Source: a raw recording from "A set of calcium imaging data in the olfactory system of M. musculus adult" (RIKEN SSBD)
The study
The authors use in vivo two-photon GCaMP imaging in adult mice, from sensory neurons to mitral/tufted (M/T) cells, to compare activity during nasal airflow and during odors at several dilutions.

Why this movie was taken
It is one of a series of trials pairing acetophenone 1:100 or guaiacol 1:1000 with periodic or continuous airflow. This one is acetophenone with periodic airflow, one artificial sniff per 0.6 s (all inferred from file labels, the sniff period also from the series' signals); at least one other trial has the same caption. The signal is from M/T cells, probably dendrites in glomeruli (inferred); GCaMP variant not recorded. Both panels show the same 509 x 24 µm strip, 0.66 µm per displayed pixel. Top: fluorescence (gray). Bottom: dF/F against the mean of 47-52 s: black no change, red +30%, yellow +80%, white +150% or more, blue -25%, cyan -50%. 207 frames, 0.106 s apart, each the mean of 3 scans, cover 47.0-68.8 s of a 76 s recording. Odor onset, about 54 s, is inferred from other sampled trials; odor end is unknown. No motion or bleaching correction, so drift or focus shifts can mimic changes.

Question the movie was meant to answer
Does the calcium signal change along the strip with periodic airflow and with odor, where, when and in which direction?

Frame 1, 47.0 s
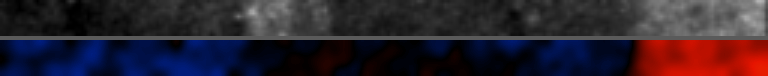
The strip crosses the mouse olfactory bulb, where mitral and tufted (M/T) cells probably spread their apical dendritic tufts inside glomeruli. Each glomerulus gathers axons from sensory neurons carrying one receptor type, and these release glutamate onto the tufts. Depolarization and spikes admit calcium, so GCaMP reports M/T activity, smoothed by the indicator's kinetics. Other work shows that many olfactory sensory neurons also respond to the mechanical force of airflow, and that periglomerular and granule cells inhibit M/T cells. A sniff alone can therefore excite some glomeruli and suppress others. The experiment asks how acetophenone changes that airflow-driven pattern.

Odor is not expected for about 7 s. Yet M/T processes at one end already fluoresce roughly 30–40% above their 47–52 s average, across about 90 µm, with a sharp border, as expected if one glomerulus acts as a unit. That average includes any sniff-locked rises and falls, so this tuft is probably caught in a high phase of airflow-driven or spontaneous activity. A second bright patch, about 55 µm wide, sits near its average, so its brightness reflects resting fluorescence or label density. Much of the remaining neuropil is slightly below average, perhaps from lower activity or inhibition, though noise or drift could do this. One frame cannot establish a rhythm.

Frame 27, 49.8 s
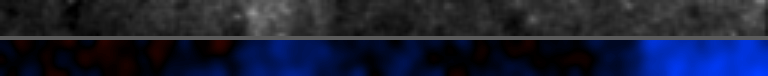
Before the expected odor, M/T tufts in at least two probable glomeruli rise and fall repeatedly, so the end tuft's drop from about 30% above average to about 25% below is a swing in phase, not lasting suppression. The end tuft is high at 47.0 and 48.8 s, three 0.6 s cycles apart, and low at similar phases near 47.4, 48.0 and 49.8 s. That fits airflow-locked input, probably from mechanosensitive sensory neurons; in rats, airflow through the nose without odor also paces M/T firing (PMC3027679).

The second patch fluctuates too, correcting my earlier reading that it only showed resting brightness. It is still high at 48.4 s, when the end tuft is already falling, and near average at 48.8 s, when the end tuft is high. Aligned by cycle, the end tuft leads by a little under 0.1 s, perhaps through different input timing or local inhibition. A uniform focus shift would not easily produce this offset. The remaining neuropil swings by only about 8% on the same beat, slightly later still. Fine landmarks do not move with it, so diffuse airflow-driven activity is a better explanation than motion.

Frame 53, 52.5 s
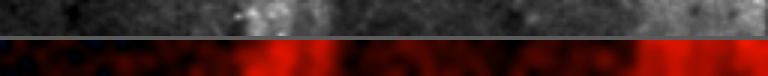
M/T tufts in both probable glomeruli keep following the airflow rhythm before the expected odor, with no clear change in strength. The end tuft swings from about 20–30% below its average at 49.8 and 51.6 s, three cycles apart, to about 25% above at 50.7 and 52.5 s, again three cycles apart. Such repeatable phase supports recurrent sniff-driven input over random spontaneous activity.

The second glomerulus also rises by about 25% at 50.7 and 52.5 s, but is still near its trough at 51.1 s, when the end tuft is already recovering. It therefore trails by a little under 0.1 s, supporting the proposed lag. Its dimmer flank swings with the bright core, so the unit is probably about 60 µm wide.

Neuropil beside the end tuft rises about 10% and stays up to 52.1 s, when that tuft is already falling below average. It follows the same beat about 0.13 s late rather than opposing the tuft, perhaps through delayed input or inhibition. The strip-wide dip at 51.1 s is the low phase of this shared beat: it recurs every cycle while landmarks stay fixed, so motion is an unlikely cause.

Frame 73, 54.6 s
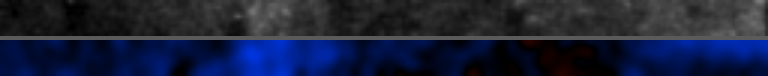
M/T tufts still follow the sniff cycle, with no clear odor response yet. Both established glomeruli peak about 20–25% above average at 52.5 and again at 54.3 s, about three cycles apart, then fall below it by 54.6 s. If odor began near 54 s, acetophenone may not yet have reached the receptors, or these glomeruli may respond weakly to it.

The neuropil beside the end tuft now looks like a third unit, about 75 µm wide. It is about 12–15% up at 53.2 and 53.9 s, when the end tuft has already dropped slightly below average, with a sharp border between them. A uniform focus shift would not produce these opposite signs, but the two are staggered rather than opposed: both rise on each sniff, the third unit about 0.13 s later. It is probably a dimmer glomerulus with delayed input or local inhibition. The neuropil flanking the second glomerulus also rises on every sniff, usually by about 10%. The strip-wide dips at 52.8 and 54.6 s are the low phase of the same beat, with landmarks in place, so they need no motion to explain them.

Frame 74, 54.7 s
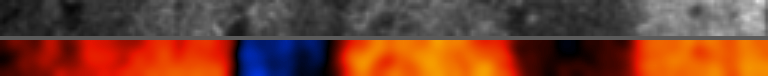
Acetophenone now probably reaches the receptors and drives a rapid, glomerulus-specific burst in M/T tufts. Within about 0.1 s, a previously quiet stretch about 120 µm wide, between the second and third units, rises from near average to roughly 50–60% above it. Its sharp borders suggest one large glomerulus or two adjoining ones. The end tuft goes from below average to about 55% above, exceeding its earlier airflow peaks and so suggesting odor added to sniff-driven input. The neuropil across the far end rises about 15–35%, more weakly and with less definite boundaries.

The second glomerulus stays 10–25% below average, but this matches its usual trough phase and need not mean odor-evoked inhibition. The third unit stays near average. Such selectivity fits different receptor types and argues against focus shift alone, although recovery from the 54.6 s dip may exaggerate the jump. Repetition on later sniffs would strengthen the odor reading.

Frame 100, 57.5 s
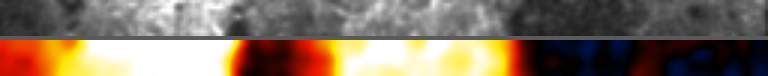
Acetophenone now drives two M/T units on every sniff, so the repeats confirm the odor reading. Both pass about 150% above average by 54.9 s, where the color scale tops out, and burst again at 55.6, 56.2, 56.8 and 57.4–57.5 s, the middle unit already slightly weaker. In between, at 56.5 and 57.1 s, they fall to only about 60–80%. Each sniff probably delivers fresh odor, while lingering activity and indicator decay keep the troughs high. The far-end unit, about 110 µm wide, is as strong as the middle one, so its weaker start was a slower rise.

The end tuft's 54.7 s burst is also repeated: it reaches about 50% on each sniff, at 55.5, 56.0, 56.6 and 57.3 s, roughly double its airflow-only peaks, then drops below average before the next. Its glomerulus therefore probably receives acetophenone input as well as airflow input. It is near average at 57.5 s only because its peak has passed.

The third unit answers odor onset with one rise of about 37% at 54.9–55.0 s, then is muted, dipping up to 9% below average. The core of the second glomerulus, away from its bright neighbors, now peaks at only about 6–11% instead of 20%. Lateral inhibition could explain both, but adaptation remains possible.

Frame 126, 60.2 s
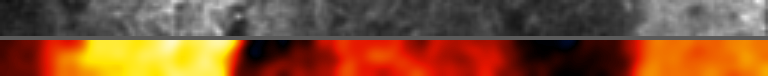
Acetophenone now divides the M/T units by how long and when they respond. The middle unit weakens: at matched sniff phases three cycles apart, it falls from about 135% above average at 57.5 s to 110% at 59.3 s, and from about 43% at 58.4 s to 30% at 60.2 s. The far-end unit also declines, but less: from 57.4 to 59.8 s its peak fluorescence rise drops by about a tenth, against a quarter in the middle unit. Odor is still arriving. Sensory adaptation or inhibition within the middle glomerulus probably differs from its neighbor's.

The end tuft still reaches 50% or more on every sniff, including 58.4 and 60.2 s, so its odor gain does not fade like the middle unit's. It peaks as the middle unit nears its trough, leading it by nearly 0.2 s. Faster access or transduction in its receptors, or airflow input arriving early in each cycle, could place it first.

The second glomerulus recovers: its core peaks rise from about 10% back to 15–17% by 58–60 s, although its troughs stay shallower than before odor. The third stays muted, so any inhibition of them is uneven. The end tuft's drop to about −20% at 58.9 s is an ordinary trough.

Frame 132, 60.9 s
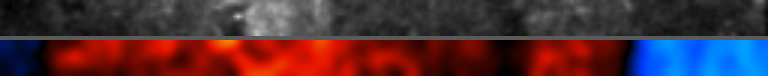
Acetophenone's drive stops and the end tuft falls silent, while another M/T unit keeps the airflow beat. The end tuft should peak again near 60.85 s. Instead it falls steadily from about 50% above average at 60.2 s to 35% below by 60.9 s, deeper than its earlier troughs. The odor responders fire one more burst, the far-end unit peaking near 140% at 60.3–60.4 s and the middle unit near 95% about 0.1 s later. Both then sink to about 15–20% without the next rise, so odor has probably ended.

The second glomerulus peaks at 60.4 s, dips, and is back near 30% at 60.9 s, about one 0.6 s cycle later. Airflow therefore probably continues, and the end tuft has stopped responding to it. Odor-triggered inhibition or a refractory period in its sensory neurons, which acetophenone had just driven on every sniff, could cause this.

The third unit climbs from near average to about 15%, perhaps released from inhibition as the responders go quiet. Fine landmarks stay put, and the opposing changes argue against a uniform focus shift.

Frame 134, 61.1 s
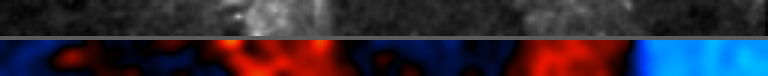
The odor responders return to baseline, and the end tuft stays suppressed although the second glomerulus still marks the sniff. The responders' next bursts were due around 60.9–61.1 s. Instead, both fall from about 15–20% above average to near it, with the middle unit slightly below. Calcium from the last burst has therefore largely cleared within a cycle, so acetophenone is no longer driving them strongly. The end tuft's fall slows and flattens at about 40% below average, probably close to its undriven level, since its baseline average included airflow-driven calcium.

The second glomerulus tops out near 30% at 61.0 s, about 0.6 s after its last peak, and is falling through 21% by 61.1 s. Its timing fits the ongoing airflow rhythm, so its height here need not mean a sudden release from inhibition. The third unit edges up to about 20%. It barely rose during odor, so its growth as the responders go silent could be release from odor-linked inhibition, though a rebound is also possible. Landmarks remain fixed, so drift is an unlikely cause.

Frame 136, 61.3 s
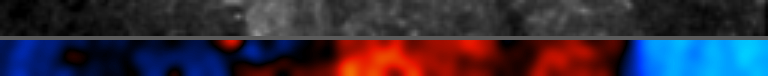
The middle M/T unit fires again at a new point in the sniff cycle, without its odor-responding partner. In about 0.2 s it climbs from slightly below average to about 25% above, with patches near 40–50%, across about 105 µm with a sharp border on the second glomerulus's side. This comes roughly 0.25 s later in the cycle than its odor bursts. The far-end unit stays slightly below average and the end tuft about 40% below, so this is not a return of the strong odor drive. Residual odor, delayed airflow-driven input or a rebound in its local circuit could produce it.

The second glomerulus drops from about 20% to average as its neighbor rises. That is its expected trough, about 0.3 s after its 61.0 s peak, so the fall does not need inhibition from the middle unit. The third unit, on the other side, dips only slightly to about 15%. Strong lateral inhibition in the mouse bulb comes from only a few, scattered glomeruli (PMC6367436), so adjacency alone is weak evidence for it. Opposing changes with fixed landmarks argue against drift.

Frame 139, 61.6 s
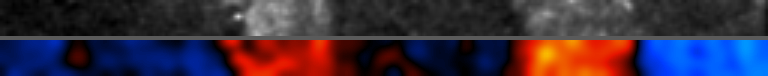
The sniff rhythm continues in the second M/T unit, and the suppressed end tuft shows a first faint answer. The second glomerulus climbs from average to nearly 30% by 61.5 s, its expected peak, while the middle unit's burst decays from about 25% to average within 0.3 s. The two now occupy opposite halves of the cycle. Lateral inhibition between them is possible, but each could simply be following airflow with its own delay.

The end tuft rises from 40% below average to about 20% below at 61.5 s, close to its expected beat, then sinks again. Its airflow input is therefore probably weak or inhibited rather than absent, and 40% below was not a fixed floor.

The third unit climbs from about 15% to over 40%, with patches near 70%, its highest level so far and slightly above its odor-onset burst. It may be rebounding or disinhibited now that acetophenone is gone. The far-end unit stays slightly below average, showing no odor response.

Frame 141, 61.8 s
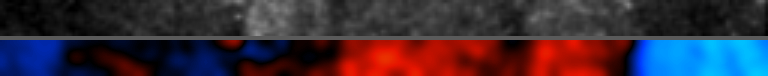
The middle M/T unit fires again about one sniff after its 61.3 s burst, which points to a delayed response locked to airflow. It stays close to average through 61.7 s, then rises to about 23% above within 0.1 s, across about 110 µm. Intrinsic bursting or residual acetophenone could contribute. However, no such series follows the odor in this mouse's continuous-airflow trials, so sniff pulses probably time it. The end tuft sinks again to about 40% below average and the far-end unit shows no clear burst.

Both neighbors lose activity, the second glomerulus from about 25% to average and the third unit from over 40% to about 20%. Their decline is already under way at 61.7 s, before the middle unit clearly rises, so this burst did not start it. It is the falling phase of their own sniff cycle. Their waning could release the middle unit from inhibition, or the units may only have different delays. Fixed landmarks make drift unlikely.

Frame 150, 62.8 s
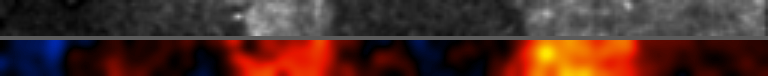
The end tuft's M/T processes regain their airflow response in steps, keeping the old beat. After no peak near 60.9 s and a faint one at 61.5 s, they reach about 6% above average at 62.0 s, sink to about 35% below at 62.4 s, then reach roughly 22% above at 62.7 s. The gradual return on schedule fits inhibition or refractoriness wearing off while sniffs continue.

The second glomerulus peaks at 62.1 and 62.8 s and dips at 62.4 s, when the middle unit fires its third burst, about 25%. These bursts at 61.3, 61.8–61.9 and 62.4 s keep the sniff interval but fall almost opposite the second glomerulus. The far-end unit shows no strong bursts, so acetophenone's main drive has gone.

The third unit strengthens to about 53% by 62.8 s, alongside the active end tuft. Silence of that tuft therefore cannot be what sustains it; recovery from odor-linked inhibition or a rebound fits better. It too now swings with each sniff, between about 17–24% and 40–53%.

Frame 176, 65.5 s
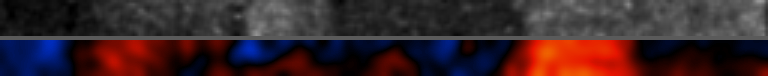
The M/T units return to a steady airflow-driven rhythm, and the middle unit's late bursts fade away. The end tuft peaks at about 25% above average at 63.3 s and over 30% from 63.8 s, with troughs near 27% below, matching its strength before odor. Its beat fits the rhythm from before its silence, so its temporary loss of responsiveness has ended.

The second glomerulus again swings on every sniff, between near average and about 20–30% above. It no longer dips as far below average as before odor. The middle unit's bursts shrink to about 17% at 63.1 s and 9% at 63.6 s, then become hard to see, so its delayed after-response lasts only a few sniffs. The far-end unit's large responses remain absent, consistent with acetophenone having cleared, though it drifts up to about 10–15% by 65.4 s.

The third unit stays well above its earlier level and swings with each sniff, from about 20–30% in its troughs to 40–50% at its peaks. This is a lasting after-response, perhaps a rebound or altered local inhibition, with airflow responses on top; with landmarks fixed, focus drift seems less likely.

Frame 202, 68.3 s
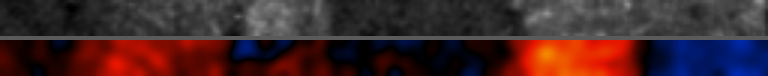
The end tuft keeps the airflow beat while the third unit's after-response begins to fade. The tuft peaks about 33% above average at 66.9 s, three cycles after its 65.1 s peak, and is about 20–25% below near 65.9–66.0 and 67.8 s, about three cycles apart. The second glomerulus also peaks at 66.9 s, near 20%, then falls to or below average. This precise repetition supports continued mechanosensory drive.

The third unit weakens unevenly, with each sniff still riding on it: its peaks go from about 50% at 65.8 s to 36–42% afterwards, and its troughs from about 28% at 66.2 s to 14% at 68.0 s. Its post-odor excitation or disinhibition is probably subsiding.

The far-end odor responder now shows a weak after-response of its own. The raised stretch, about 50–60 µm wide, is the part of that unit nearer the strip's end, and it averages about 20% above baseline. The whole unit rises and falls on the sniff beat, peaking about 0.25 s after the end tuft, so slow drift alone would not explain it. The middle unit stays near average with no clear burst, consistent with acetophenone having cleared.

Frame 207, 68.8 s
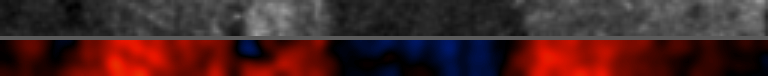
The M/T units complete one more airflow cycle, and its order supports the lag proposed early on. The end tuft bottoms out near 23% below average at 68.4 s, jumps from about 11% below to 34% above within 0.1 s at 68.6 s, and is back near average by 68.8 s. This is about three cycles after its 66.9 s peak. A rise this abrupt across the whole tuft suggests synchronous mechanosensory input. The second glomerulus is lowest at 68.4–68.5 s and reaches about 17% only at 68.7 s, roughly 0.1 s later, so input timing or local inhibition probably differs between them.

The third unit slips from about 38% to 24% without following the end tuft's jump, as its post-odor excitation or disinhibition continues to fade. The middle unit sinks slightly below average. The far-end unit shows no burst, so acetophenone's strong drive is absent while airflow responses persist, but its weak after-response remains, at about 12–21%.

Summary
M/T cells probably receive sensory-neuron glutamate in separate glomeruli, while local interneurons inhibit them; GCaMP reports the resulting calcium. From 47.0 to 54.3 s, all units followed a 0.6 s beat: the end tuft led by ±27%, the second glomerulus came a little under 0.1 s later, and the other units swung by about 8% roughly 0.1 s behind. At 54.7 s, acetophenone probably arrived: the middle unit and end tuft rose, followed by the far-end unit. The middle and far-end units then burst on every sniff past 150% above baseline, the middle one weakening most. The end tuft peaked near 50% on every sniff until 60.2 s. The third unit rose once, to 37% at 54.9 s, then was muted. After 60.5 s the strong bursts ended, so odor had probably gone. The end tuft skipped a beat, then recovered over the next few sniffs, while the second glomerulus kept the rhythm. The middle unit fired a fading series of late-phase bursts. The third unit stayed raised, fading from about 66 s but still 24–37% up at the end. The far-end unit gained a weak after-response.

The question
Yes, with the causes partly inferred. Calcium changes with both likely drives, differently in each unit. Airflow-locked swings recur before odor and afterwards. In this series' continuous-airflow trials they are absent before odor, which supports airflow as the pacemaker. Odor strongly raises the middle and far-end units (54.7–60.5 s) and roughly doubles the end tuft's peaks. That tuft also responds to acetophenone under continuous airflow. The third unit and, early on, the core of the second are muted during odor, which suggests but does not prove inhibition. Afterwards the end tuft is suppressed (60.8–61.9 s) and the third unit raised. A repeat trial shows the same sequence. Landmarks shift by less than about 0.2 µm, so lateral drift is not the main cause. Without an airflow trace, exact odor times or a blank-odor control, mechanisms remain inferred.

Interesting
1. The end tuft skips the beat at 60.9 s, answers faintly at 61.5 s and recovers by about 63.8 s, on its old phase. The second glomerulus keeps cycling, so stopped airflow is unlikely. In a guaiacol trial with periodic airflow the same tuft stays suppressed until about 64 s. Odor-triggered inhibition or reduced sensory-neuron responsiveness could explain this. Record airflow and sensory-terminal calcium together, then block inhibition locally.

2. The middle unit bursts at 61.3, 61.8–61.9, 62.4, 63.1 and 63.6 s, shrinking, nearly opposite the second glomerulus. These bursts keep the sniff interval but come about 0.25 s later in the cycle than its odor responses. They recur in the repeat trial and not under continuous airflow. Delayed airflow input or inhibition early in the cycle could shift them; mutual inhibition is a guess, because the neighbors began falling before the second burst. Strong lateral inhibition comes from few glomeruli in other work (PMC6367436). Silence one glomerulus optogenetically.

3. The third unit exceeds its earlier level for about 8 s after odor, as it also does in the repeat and in continuous airflow, so sniff pulses are not needed. Rebound, disinhibition or lingering odor could prolong it. The elevation is fairly certain; the mechanism is unknown. Compare clean-air trials, vary odor duration, and image sensory terminals.

